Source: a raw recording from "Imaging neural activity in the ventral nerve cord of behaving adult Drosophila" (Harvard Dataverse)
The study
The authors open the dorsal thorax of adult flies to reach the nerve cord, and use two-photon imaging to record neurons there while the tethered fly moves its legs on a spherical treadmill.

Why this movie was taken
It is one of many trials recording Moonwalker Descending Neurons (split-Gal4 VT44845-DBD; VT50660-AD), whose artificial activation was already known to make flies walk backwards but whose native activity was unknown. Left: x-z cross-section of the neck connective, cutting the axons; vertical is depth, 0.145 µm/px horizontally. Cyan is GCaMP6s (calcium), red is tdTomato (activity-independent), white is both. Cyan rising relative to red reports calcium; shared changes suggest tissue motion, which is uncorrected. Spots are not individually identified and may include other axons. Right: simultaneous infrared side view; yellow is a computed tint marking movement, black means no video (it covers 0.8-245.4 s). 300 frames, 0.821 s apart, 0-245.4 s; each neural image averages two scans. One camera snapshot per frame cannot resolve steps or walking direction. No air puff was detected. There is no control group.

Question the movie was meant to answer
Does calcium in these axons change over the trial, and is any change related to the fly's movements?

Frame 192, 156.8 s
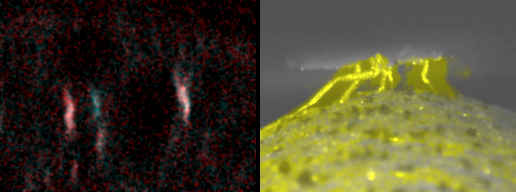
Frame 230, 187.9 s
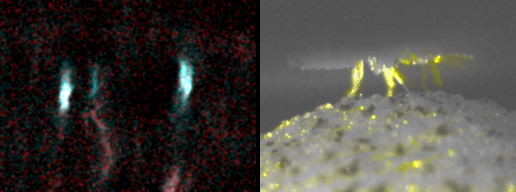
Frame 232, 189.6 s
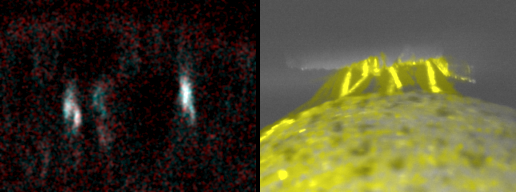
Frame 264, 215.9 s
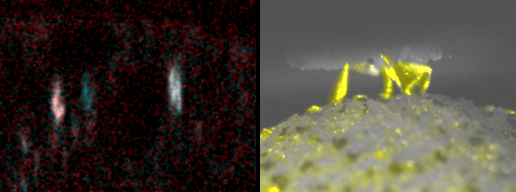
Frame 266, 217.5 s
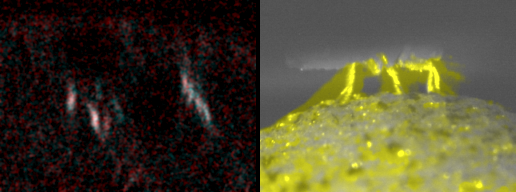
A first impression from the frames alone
Calcium in both main bundles starts to rise as the fly halts and keeps rising before the legs move again. Seen: the GCaMP6s:tdTomato ratio begins climbing at 183.8 s as the ball stops under planted legs. It is higher at 184.7 s in near-stillness, peaks at 187.1 s with the legs gathered, and falls by 189.6 s as vigorous movement resumes. The other strong events rose during movement. Known: driving these neurons makes flies walk backward, which requires forward stepping to be interrupted. Inference: the axons may help halt one action before another begins, or may fire during a held state. The 235.6 s stop without a strong event shows that stopping alone is not enough, and this is one event.

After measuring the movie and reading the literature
Backward-walking axons brighten around one brief stop
In one event, calcium in axons from a fly line that labels backward-walking neurons began to rise while the fly stood briefly still, but about three quarters of the rise came after it moved again, first with a small backward step, and seven of this animal's eight stops showed no such rise.

Moonwalker neurons make a fly walk backward when driven. The first reader saw calcium in both main bundles begin to rise as the fly halted at 184 s, and asked whether the axons help stop one action before another begins.

What cannot be shown comes first. This is one event. In this trial calcium does not clearly lead backward steps, and decay-corrected drive is no larger in backward than in near-still frames (0.16 v 0.14, p=0.29). Only 2 of 6 calcium onsets have a trackable backward step nearby. Halts are no more often followed by a rise than chance in this animal: 1 of 5 here, 0 of 3 in its second trial.

The rise itself is real. Both bundles brighten against steady tdTomato, from a ratio of 0.60 to 1.63 in about four seconds, whichever mask is used. The first point, 183.9 s, is weak, because GCaMP in the left bundle dipped and only red fell further. By 184.7 s, with ball and legs nearly still, the rise is clear in both. But only a quarter of the climb falls in the two still frames. Legs move again from 185.5 s, and the peak falls in a frame full of ball movement.

What followed the stop can partly be read from the ball. Its texture does not move between frames 225 and 226, then shifts 13-19 pixels toward the fly's front by frame 228 in all six patches, a small backward step. The next interval is too fast to follow. In both trials of this fly, drive is larger with backward than forward rotation (p<=0.004 for assumed decay of 0.8-3.5 s; p=0.07 in this trial with no correction); in the second trial backward also exceeds still. So recruitment around a reversal is the most likely reading, at about even odds. The source paper reports MDN activity before brief backward walking, and cautions that the indicator cannot fix the order.

Fly1 differs: calcium climbed in four of five halts, more than any shifted trace, in some for about five seconds with red steady and the ball almost motionless. One climb began before the halt, and slight backward drift accompanied early frames. Fly3 is at chance, 2 of 9. Activity in standing therefore rests on one fly and unidentified spots.

Display and averaging limit timing: each image averages two scans over 0.8 s, camera sync is good to about one frame, and saturation trims the peak. They could shift the onset by a frame; they would not create a rise in one colour only. Known circuits offer a cause, MDN exciting Pair1, which arrests forward movement, but nothing here tests it. What is left as new is the halt-aligned count; the full dataset's ball-sensor records could decide it.

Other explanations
1. Activity tied to standing or halting itself. For: main drive in near-still frames equals backward frames; decay-corrected drive during halts averages slightly above the trial mean in main (0.14 v 0.09) and trial 1511 (0.18 v 0.12), though this depends on the assumed decay; in fly1 left-bundle ratio climbs 0.80 to 3.18 (f139-145) and 1.62 to 3.38 (f242-248) with red steady and the ball almost motionless. Against: 7 of 8 halts of this fly lack the rise and most follow an event and fall; in fly1 the 164-171 s halt lacks it, the 198 s rise starts about two frames before the halt, and 1-6 px backward drift accompanies early halt frames. About 0.3.
2. Backward jerk missed at the end of f224, with indicator lag. For: f224-225 is untrackable. Against: the ratio keeps climbing through the second still frame. About 0.2; overlaps with the best explanation.
3. Ordinary fluctuation for the first two points, then a movement-linked event. For: 7% base rate, weak first left point, and a halt count at chance in this fly. Against: monotonic in both bundles into the trial's largest event. About 0.2.
4. Motion, focus or mask artefact. Against: stable red; three mask choices agree. About 0.03.
5. Front-leg lifting or grooming. It coincides with falling calcium here (188-189 s) and mostly in fly3 at 63-72 s. About 0.05.

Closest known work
PMC6197219 (opened, passages; source, nearest): same line and data; MDN events followed by backward rotation. Left as new: only the halt-aligned count, which is at chance in two of three flies, and fly1's rise in standing.
PMC6097840 (opened, passages): larval MDNs drive backward crawling and stop forward crawling through Pair1. Same pairing of halt and reversal; larva, evoked.
PMC8298091 (opened, passages): MDN-Pair1 connection is re-established in the adult and Pair1 activation arrests forward walking. Possible mechanism, not tested here.
PMC7710706 (opened, passages): MDN targets for backward stepping; cites sustained MDN calcium during backward bouts (cited paper not opened).
PMC11446846 (opened, passages): dedicated halt neurons; MDN used as a walk neuron.
PMC9605690 (opened, passages): population recording; very few descending neurons encode resting; backward walking not analysed.
PMC13001486 (opened, passages): synchronous MDN firing needed to start backward walking.

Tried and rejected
Tissue motion, focus and mask bias: rejected. Duplicate frames: none. Stillness by itself raising the measured ratio: rejected, most halts in this fly fall. Patch matching fails on fast ball motion, so a sphere-rotation fit with an unrelated-frame null was used; its first arc fit was contaminated by legs and redone. Trial 1511 was fitted to frame 288 only. Fly1 and fly3 direction used patches only. A general rule that halts raise calcium: rejected in this fly and fly3. Calcium clearly leading reversal: not shown in this trial. My first draft said 'firing begins before the fly reverses'; this was withdrawn.

